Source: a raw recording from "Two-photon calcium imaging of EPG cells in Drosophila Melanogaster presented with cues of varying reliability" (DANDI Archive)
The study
The authors image EPG neurons, the head-direction (compass) cells of the Drosophila central complex, in head-fixed flies walking on an air-supported ball, with a visual stripe and/or wind as direction cues. They ask how cue reliability shapes the head-direction signal and how cues are combined and learned.

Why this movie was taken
It is one of many recordings, not chosen for what it shows. Adult female fly 41 (60D05/GCaMP7f) has a bright stripe as its only cue, in closed loop (moving with the fly's own turns), after a block pairing stripe and wind. The protocerebral bridge runs across the frame; each half maps the full circle of directions. GCaMP7f brightens with calcium. Top: fluorescence, mean of 12 planes. Bottom: rise above each pixel's 20th percentile; leftover brain movement also shows there. 183 frames, about 0.33 s apart, 0 to 59.49 s; three volumes averaged per frame, motion-corrected, smoothed, rotated 90 degrees; scale not recorded. Cumulative heading: 0 to 227° by 19.5 s, constant to 25.5 s, 316° by 34.5 s, nearly constant to 51 s, then 431° at 58.5 s. The stripe is not visible in the frames.

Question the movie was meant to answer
How is activity distributed along the bridge over time, and how, if at all, does it relate to the fly's heading?

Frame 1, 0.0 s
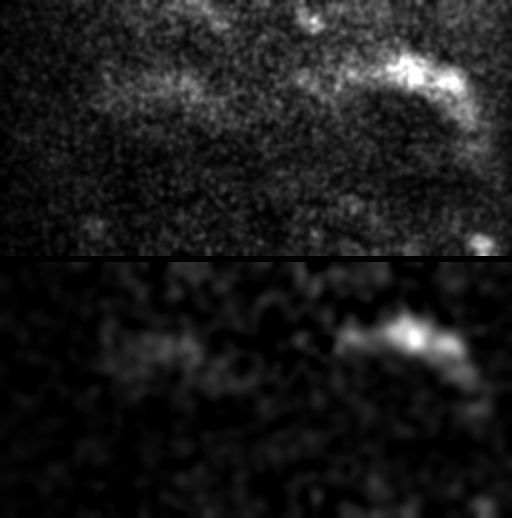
EPG neurons are the fly's compass cells. From other work, each has dendrites in one wedge of the ellipsoid body ring and sends an axon to one glomerulus in one half of the protocerebral bridge. Neighbouring EPGs support each other through recurrent loops while broad inhibition, partly through Delta7 neurons in the bridge, suppresses the rest, so one bump of activity survives on the ring and appears as a matching bump in each half of the bridge. PEN neurons push the bump round as the fly turns, and ring neurons carrying visual input, through plastic inhibitory synapses, tie it to the stripe. The recording probes whether the bump follows heading when the stripe is the only cue, after a block that paired it with wind.

At the start, the EPG axons already hold a localized calcium peak: GCaMP7f is brightest in neighbouring mid-to-outer glomeruli of one half, with a weaker shoulder toward the midline. The other half shows only a faint, broad rise, probably the partner bump. Its weakness may reflect uneven labelling or imaging depth rather than weaker firing. One frame cannot link this position to a heading, because each fly's compass has an arbitrary offset; the coming turns will test that.

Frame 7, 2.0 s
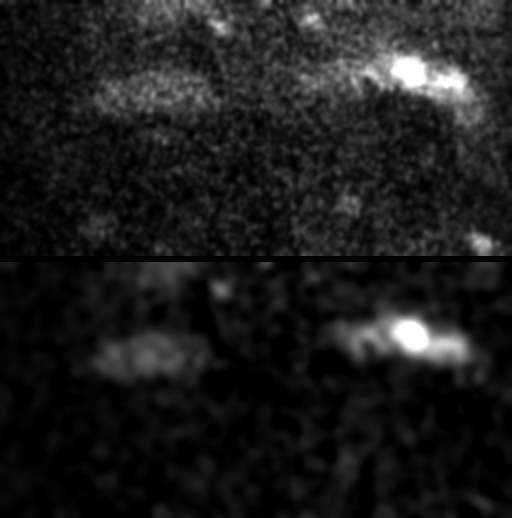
The EPG network holds its activity bump nearly in place: the calcium peak stays in the same mid-to-outer glomeruli throughout, as expected when local excitation sustains the active cells and inhibition quiets their neighbours. Around 1.0 to 1.3 s the peak dims and activity extends into the outermost glomeruli, but by 2.0 s that tail has faded and the original glomerulus is brighter than at the start. This looks like fluctuation in bump shape rather than travel along the bridge.

The other half also brightens modestly into a clearer broad patch, which supports reading it as the partner bump, though slight movement in depth could contribute. In other recordings EPG bump amplitude rises with turning speed (PMC5440168), so a change in the fly's movement might explain the gain.

The heading record already stands at 36° by 1.5 s and about 42° by 2.0 s, nearly one glomerulus at about 45° each, while the bump's centre has shifted only about 15°. The bump therefore lags the turn so far, which is too little to decide whether it follows heading.

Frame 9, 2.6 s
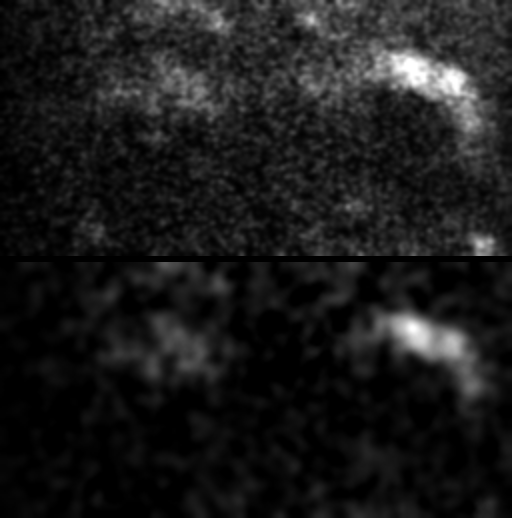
The EPG bump spreads and tilts toward the outer end of the brighter half. Its strongest glomerulus stays put and still bright at 2.3 s, then dims by 2.6 s as its outer neighbour nearly matches it and calcium rises in the outermost glomeruli. The shoulder toward the midline fades, so this is redistribution rather than simple dimming.

In the other half, the faint partner patch becomes patchier and appears weighted toward the midline. From other work, the two bumps move the same way across the bridge, outward in one half and midline-ward in the other, so this pairing fits a small rotation of one ring signal, perhaps driven by PEN input during a turn. GCaMP7f decay is quick enough to let the old peak fall this fast.

A similar outward tail at 1.0 to 1.3 s faded again, and slight tissue movement could add to the change, so sustained travel, and any link to heading, remains unproven.

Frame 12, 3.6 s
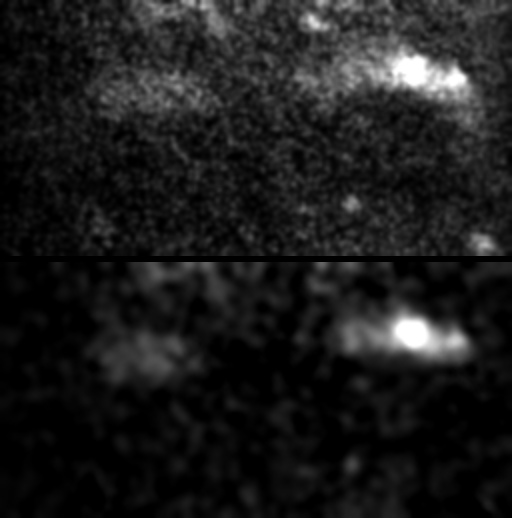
The EPG network pulls its bump back from the outer end of the brighter half and concentrates it again. Calcium in the outermost glomeruli falls by 2.9 s and is almost gone by 3.6 s, while the original peak glomerulus brightens beyond its 2.6 s level and a shoulder toward the midline returns. The fainter partner patch meanwhile shifts from its midline-ward side toward the outer part of its half. Both halves therefore move the same way across the bridge, as one rotating ring signal would require. The peak glomerulus stays in place, which argues against tissue drift as the whole explanation.

The outward tilt at 2.6 s now looks like a brief excursion, not the start of sustained travel. The heading record climbs throughout, from about 50° to about 67°, with no reversal at its 1.5 s sampling, and the bump's centre moves about 20 to 25° with it. So PEN neurons signalling the ongoing turn, rather than a counter-turn, probably drive this step, and the excursion itself may have been noise that recurrent excitation and stripe-driven ring neuron input corrected. The stronger peak probably reflects renewed local excitation and inhibition of the flanks.

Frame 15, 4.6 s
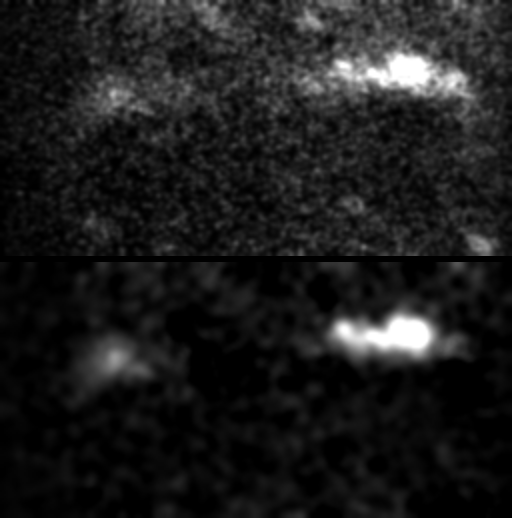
The EPG bump is now shifting toward the midline in the brighter half, recruiting new cells ahead of it while those behind fall quiet. Calcium climbs step by step from 3.6 to 4.6 s in the midline-side glomeruli, until a second peak joins the original one, while the outer neighbour falls to about half. In the other half, the partner patch tightens and moves outward. The two halves again move the same way across the bridge, now more clearly than at 2.6 s and in the opposite direction, which supports a single rotating ring signal over tissue drift.

PEN input during a turn probably excites the EPGs ahead, while inhibition, partly through Delta7, silences the trailing ones. The original glomerulus still looks brightest, but it has about twice its midline-side neighbours' baseline and reaches the top of the display range, so it hides how far the bump has moved. Taking both halves relative to their own ranges, the centre has moved about 60 to 65°, nearly one and a half glomeruli since the start. The heading record gives about 85° by now. The bump thus follows in the expected manner with a lag of about 20°, compatible with heading tracking but not yet proof of it.

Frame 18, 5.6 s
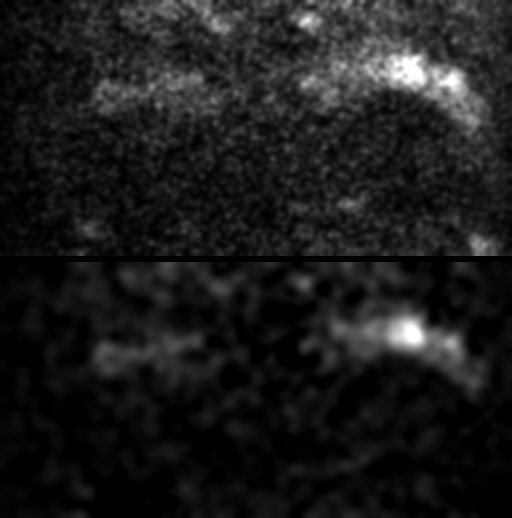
The EPG network briefly loses its compact bump and falls back to weaker, more widely spread activity. Through 5.2 s the original glomerulus and its midline-side neighbours stay strongly active, with only a slight return of the outer tail. In the single frame at 5.6 s calcium drops sharply in the midline-side cells, the original glomerulus remains the peak but is smaller and dimmer, and a tail rises through the outermost glomeruli. The partner patch, already easing back from its outer position, flattens into a faint band reaching toward the midline.

Both halves lean back the opposite way, by about 10 to 15°, but the loss of amplitude is larger. Such a dip, seen in one frame, cannot by itself undo the midline-ward shift of 4.6 s. Weaker recurrent drive could momentarily loosen the inhibition that keeps the bump narrow. A brief movement in depth remains possible, although the surrounding tissue stays aligned. The heading record climbs on from about 85° to about 95°, so the backward lean does not follow a recorded turn.

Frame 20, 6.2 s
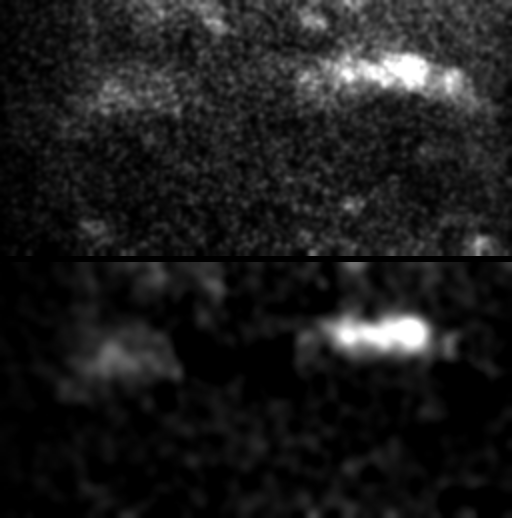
The EPG network rapidly rebuilds a strong bump, now extended toward the midline. In the brighter half, the midline-side glomeruli regain calcium by 5.9 s, and by 6.2 s they form a nearly continuous bright run with the original glomerulus, which also brightens. The outermost tail fades over the same steps. The partner patch loses its midline-ward side and gathers in the outer part of its half, so both halves again shift the same way across the bridge.

Renewed PEN drive, probably with recurrent excitation, could recruit the EPGs ahead while inhibition silences those behind. The same shift seen at 4.6 s is back within two frames, so the collapse at 5.6 s was a brief dip in gain rather than a return of the bump to its old place. The bump's centre now lies about 65 to 75° from its starting position, roughly one and a half glomeruli, against about 102° in the heading record. Direction fits heading tracking, with a lag of some 30°.

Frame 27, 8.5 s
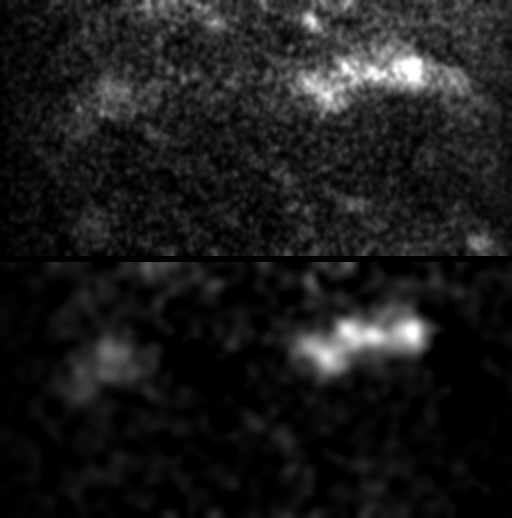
The EPG bump keeps moving toward the midline in the brighter half, recruiting cells there faster than it seems to release those behind. Calcium first rises faintly in the next midline-side glomeruli at 6.5 to 6.9 s, levels off until 7.8 s, then climbs to a distinct new peak by 8.5 s. The original glomerulus stays bright until 8.2 s and then dims, and the outermost glomeruli are nearly silent. The partner patch fluctuates but remains in the outer part of its half, with a weak outward lobe, as a rotating ring signal would predict.

This is the farthest midline-ward advance so far, so sustained travel now looks more likely. The original EPGs have outlasted GCaMP7f decay and are probably still firing, though their high baseline and saturated display exaggerate them beside their dimmer neighbours. The broad bump may mean that PEN drive recruits ahead while inhibition trims the rear more slowly. The heading record gains only about 17° here, reaching about 119°, while the bump's centre gains about 30° and reaches about 95 to 100°. The bump is catching up, compatible with tracking but not proof of it.

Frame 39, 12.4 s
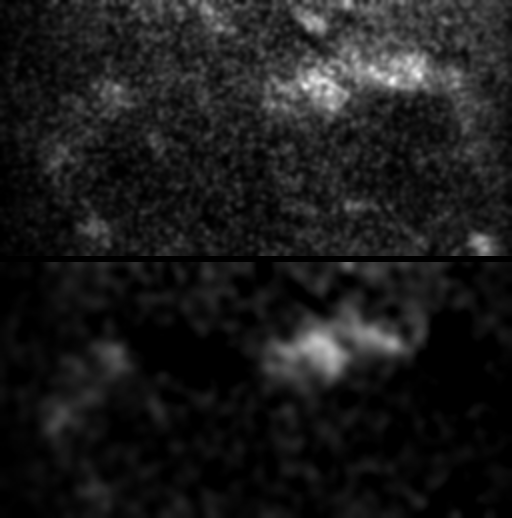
The EPG bump now shifts its weight toward the midline in the brighter half, releasing the cells behind as well as recruiting ahead. The handover is uneven: the original glomerulus is strong at 9.2 s, weakens at 9.8 s as a midline-side peak takes over, and partly recovers at 10.5 s, so the dimming noted at 8.5 s was not yet a lasting release. From 11.1 s the midline-side peak leads, and by 12.4 s calcium spreads one step further toward the midline while the original glomerulus is much dimmer. The partner patch gains a lobe farther out from 11.1 s, as a single rotating ring signal predicts.

PEN drive and trailing inhibition probably explain this alternating advance. The heading record rises from about 119° to about 179°, four glomeruli from the start, and the bump's centre moves from about 100° to about 140 to 150°, a little over three. Both travel the same way by roughly one glomerulus in this interval, with the bump trailing by about 30°, which strengthens the case for heading tracking. The bump is also dimmer and still broad, perhaps from weaker recurrent drive or a slight depth shift.

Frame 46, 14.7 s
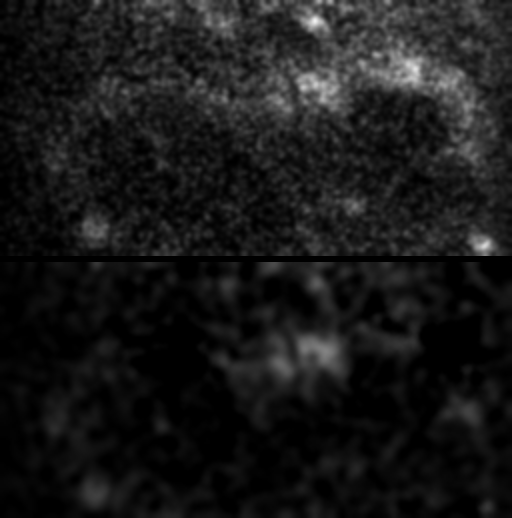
The EPG bump completes its handover toward the midline in the brighter half while weakening. The original glomerulus fades by 13.1 s, flares back at 13.7 s, and by 14.7 s is close to its own baseline, though its raw fluorescence stays high. The midline-side cells keep the peak, and a further lobe nearer the midline strengthens from 14.1 s. In the partner patch, the inner lobe fades before the outer one, as the same rotation predicts.

Faint calcium also appears at the outer end of the brighter half and beside the midline in the fainter half by 14.7 s. Because each half maps a full circle, a bump nearing the end of one half should re-enter at its other end, so this may be the start of wrap-around; at this amplitude, tissue movement could also produce it.

The fly has almost stopped turning: its recorded heading goes from about 179° to 186° and back to about 180°. The bump nevertheless advances by about 30° to about 165 to 180°, so it closes its lag and now sits where heading predicts. Its amplitude falls as turning stops, probably because movement-dependent gain drops, with activity split across the map's edge adding to the dimming.

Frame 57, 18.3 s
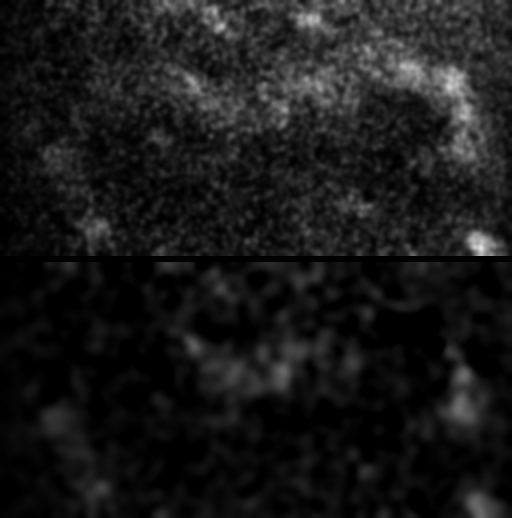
The EPG bump wraps around the edge of the bridge map, the clearest sign so far of a continuous ring signal. In the brighter half, the midline-side peak holds to 16.0 s and then fades, while the outermost glomeruli brighten from 16.0 s and become that half's strongest site by about 17 s. The glomeruli between stay quiet, so activity re-enters at the far end instead of sliding back outward.

The fainter half fits the same rotation: its outer-end patch lingers faintly while diffuse calcium grows in its midline-side glomeruli from about 16.5 s. This strengthens the tentative wrap-around reading at 14.7 s; slight tissue movement may add to the outer signal, but hardly explains the matched changes.

PEN drive probably carries activity around the ring, with inhibition silencing the cells behind. The heading record jumps from 179° at 15.0 s to 217° at 16.5 s and then levels off near 226°; the bump makes its crossing at the same time, moving from about 175° to about 225 to 245°, five glomeruli from its start. Timing and distance both favour heading tracking. Amplitude stays low even during this turn, probably in part because activity straddles the map's edge.

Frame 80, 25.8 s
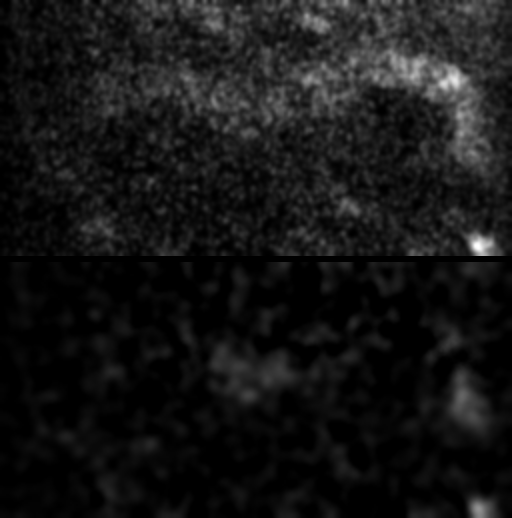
The EPG network now holds its bump in one place, as a compass should when heading stops changing. The outermost glomeruli of the brighter half keep their calcium peak throughout, and a second patch persists around the midline. Its internal peaks shift and it fades to its weakest at 24.5 s before partly recovering, but neither site travels along the bridge. Six seconds far outlasts GCaMP7f decay, so these EPGs must still be firing, probably sustained by recurrent excitation and anchored by ring neuron input from a stationary stripe.

In the fainter half, the outer-end patch fades early and is essentially gone by 25.8 s while the midline side stays active, so that half now completes the wrap-around begun at 18.3 s.

Heading is listed as constant from 19.5 to 25.5 s, so this match between a still fly and a still bump adds to the case for tracking. The patches are dim, probably because the fly is walking little; elsewhere, bump amplitude falls at rest.

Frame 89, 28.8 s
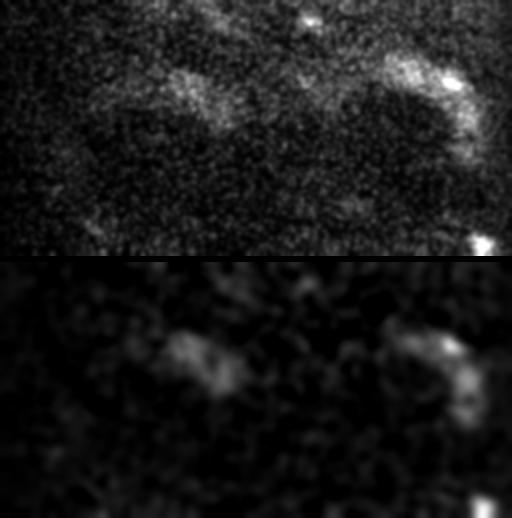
The EPG bump starts travelling again in its earlier direction and regains strength, as the listed heading resumes turning after 25.5 s. Until 26.8 s both sites stay weak. In the brighter half, the outermost glomeruli then strengthen by 27.5 s and recruit their inner neighbour by 28.1 s. By 28.8 s calcium extends to mid-to-outer glomeruli, where a new local peak forms while the outer end stays active. In the fainter half, the patch leaves the midline and brightens farther outward. Both halves therefore move the same way across the bridge, continuing the rotation after wrap-around.

PEN drive from a renewed turn probably recruits EPGs ahead, while renewed walking may raise the overall gain. Steady turning since 25.5 s would give only about 33°, under one glomerulus. The bump's centre moves roughly one, but its leading edge goes farther. The direction and timing thus support tracking better than the exact distance does; movement in depth could exaggerate the abrupt final spread.

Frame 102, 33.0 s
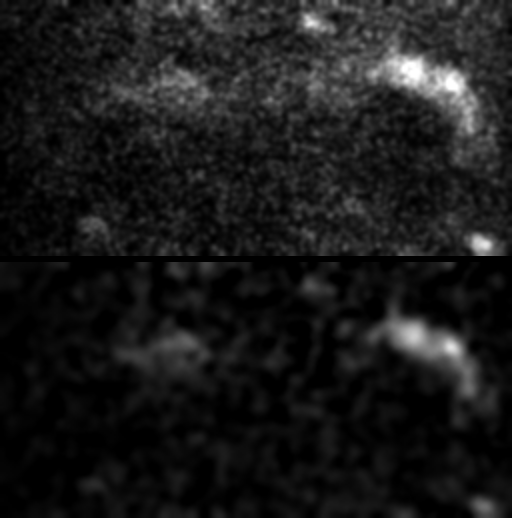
The EPG bump advances toward the midline in the brighter half, but in surges. The inner part of the 28.8 s spread is lost by 29.4 s, returns at 30.7 s and shrinks again at 31.7 s, so that spread overstated the lasting movement. From 32.4 s the advance resumes, and by 33.0 s calcium is concentrated in the mid-to-outer glomeruli and their midline-side neighbour, while the outermost cells are nearly silent. The partner patch moves outward too, losing its midline-side portion, as one rotating ring signal predicts.

PEN drive probably recruits the EPGs ahead repeatedly until inhibition finally quiets those behind; brief turns or slight depth movement could cause the reversals.

The net movements agree, about 50° in the heading record and about 35 to 40° in the bump, close to one glomerulus each, but their timing does not. Heading climbs mainly before 31.5 s, from about 259° to 305°, while the bump's centre ends that stretch where it began; the bump then jumps about 35 to 45° between 31.7 and 33.0 s, when heading adds only a few degrees. It ends about 20° ahead of heading relative to the first frames. A weak bump may be following late, or its offset to heading may be shifting; its breadth leaves both open.

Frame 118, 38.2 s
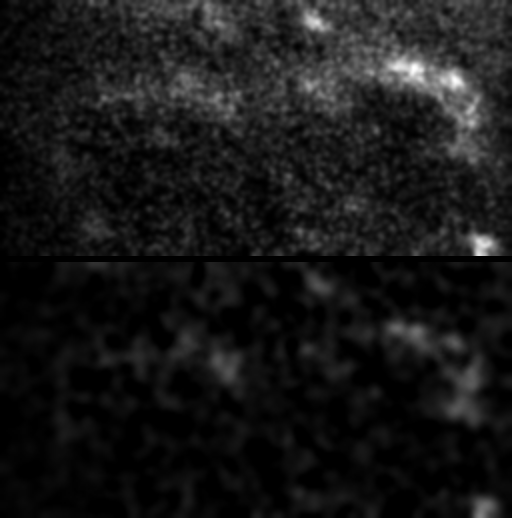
The EPG bump stops advancing as the turn ends, then weakens, broadens and leans back. Until 34.6 s the brighter half still shifts its weight toward the midline, with the midline-side glomerulus strengthening while its outer neighbour dims. By 35.6 s that peak has dropped sharply. Calcium then spreads along the outer arm, the outer neighbour leads by 37.3 s, and by 38.2 s the outermost glomeruli match the faint remaining inner sites. The partner patch moves toward the midline from 35.6 s, so both halves fit a small reverse rotation better than dimming alone.

The halt matches the listed heading, nearly constant from 34.5 s. The fall in amplitude repeats the earlier pause, probably because less walking lowers the network's gain and loosens the competition that keeps the bump narrow. The backward lean is unexplained by heading: a weak bump may be drifting, or stripe input may be correcting one that had run ahead. Depth movement could contribute to the abrupt dimming by 38.2 s.

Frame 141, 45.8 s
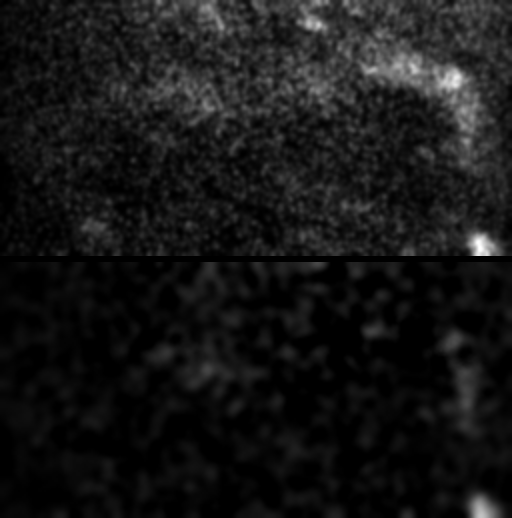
The EPG network stays weak, and its bump slips slowly backward while the recorded heading does not change. In the brighter half, calcium falls further by 39.6 s, then the lead alternates: midline-side glomeruli form a modest peak at 41.8 s, the outer arm takes over at 43.1 s, and by 45.8 s only a dim outer trace remains.

The partner patch stays faint and diffuse. A single bright spot at 43.1 s lies farther outward, but averaged over two-second stretches its weight moves toward the midline as the brighter half's weight moves outward. One rotating ring signal should move both the same way across the bridge, and here they do: the bump recovers part of the lean noted at 38.2 s by about 41 s, then retreats some 15 to 25°. By 45.8 s it sits roughly 25 to 55° behind the fixed heading of 316°.

Low gain at rest probably weakens both recurrent excitation and the inhibition that selects one peak, so noise or small asymmetries in the network can let the bump slide, as in ring-attractor models (PMC9286743). The stationary stripe does not prevent it here. So dim a bump is a poor readout of direction, and slow tissue movement could contribute, but matched shifts in the two halves favour a real drift.

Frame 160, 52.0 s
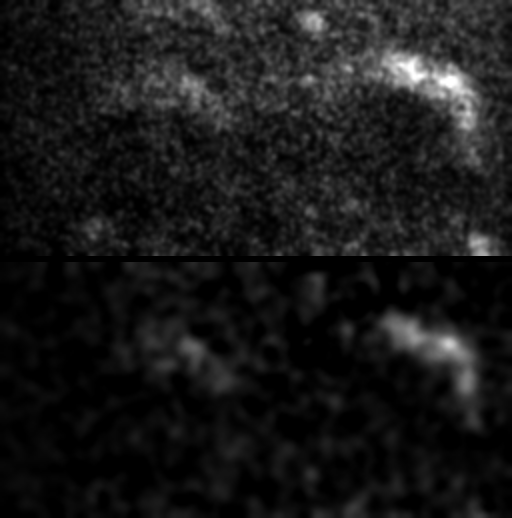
The EPG network first drifts further back in its weak resting state, then rebuilds a strong bump within about a second and returns it to where heading predicts. Until 50.0 s the brighter half holds only dim calcium that settles in its outermost glomeruli, while the partner patch lies close to the midline. Both halves place the bump some 35 to 70° behind the fixed heading of 316° at about 49 s. By 51.0 s activity reaches inward, and by 52.0 s mid-to-outer and midline-side glomeruli are bright while a weaker outer tail remains. The partner patch brightens and spreads outward, so both halves resume the direction of travel seen during earlier turns.

The bump's centre advances about 40 to 70° from its farthest point back, yet the heading record adds only about 9° by 52.0 s. Most of this advance therefore cancels the earlier drift: the bump lands near 320°, close to the recorded 325°. Renewed walking probably raises gain, restoring recurrent excitation and competition, and ring neuron input from the stripe could then pull the bump back into register, with PEN drive adding the turn itself. The dim resting signal may instead have misplaced the bump. A structure outside the bridge fades mostly before the surge, so tissue movement hardly explains it.

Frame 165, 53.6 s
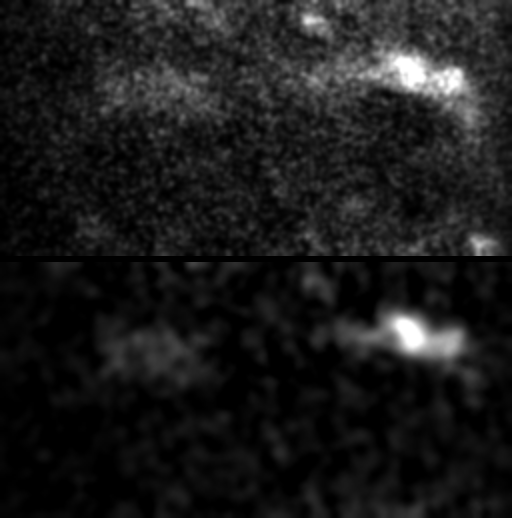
The EPG bump sharpens as it rotates, handing its peak to the midline-side glomeruli of the brighter half. These cells take the lead by 52.3 s, brighten strongly by 53.0 s and hold the peak, while the outer tail weakens unevenly and is nearly gone by 53.6 s. A faint shoulder then extends toward the midline. The partner patch stays weak and diffuse but shifts outward, as one rotating ring signal requires.

PEN drive probably recruits the EPGs ahead, while stronger recurrent excitation and Delta7-related inhibition suppress those behind; the high gain fits renewed walking. Slight tissue movement may exaggerate the final narrowing.

The heading record adds about 29° here, reaching about 354°, while the bump's centre shifts about 55 to 65°, more than one glomerulus. The activity pattern now resembles the one at about 3.6 s, when heading was about 67°, although heading is only just completing its circle. Return to the same region supports tracking around the ring, but the bump now runs well ahead of the offset it held in the first seconds, when it lagged the turn.

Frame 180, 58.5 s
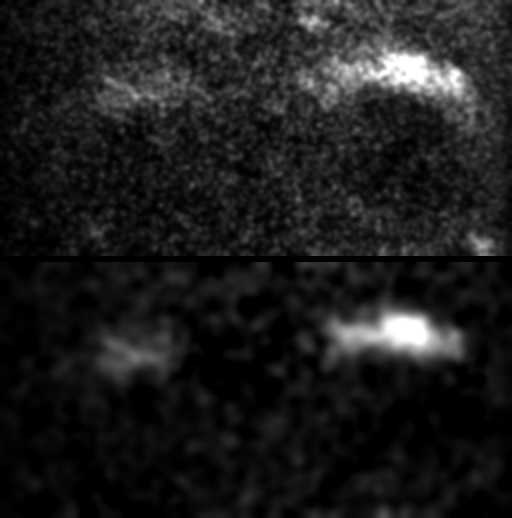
The EPG bump stays strong but advances in fits, stretching toward the midline, pulling back, then stretching again. In the brighter half, the leading glomerulus holds the peak throughout, though its high baseline and saturated display favour it. Midline-side cells brighten from 54.3 s and form distinct lobes by 55.2 s, fade from 55.6 to 57.2 s as the outer neighbour regains weight, and return by 58.5 s. The partner patch matches this: it lies outward, leans midline-ward at 56.2 s, then gathers in the outer part of its half by 58.5 s. Both halves therefore swing together, favouring back-and-forth rotations of one ring signal over tissue drift.

These swings do not simply copy the heading record. The bump runs forward about 30° while heading pauses near 362° between 54.0 and 55.5 s, falls back about 30° by 56.5 s although heading has started to climb, and then advances again as heading reaches 431°. Stripe input or recurrent dynamics may have corrected a bump that overshot, with PEN drive carrying it forward afterwards. By 58.5 s the activity pattern matches that at 3.9 s most closely. Heading was then about 73° and is now 431°, which is 71° after one full circle, so the bump has returned to its early place for the same direction.

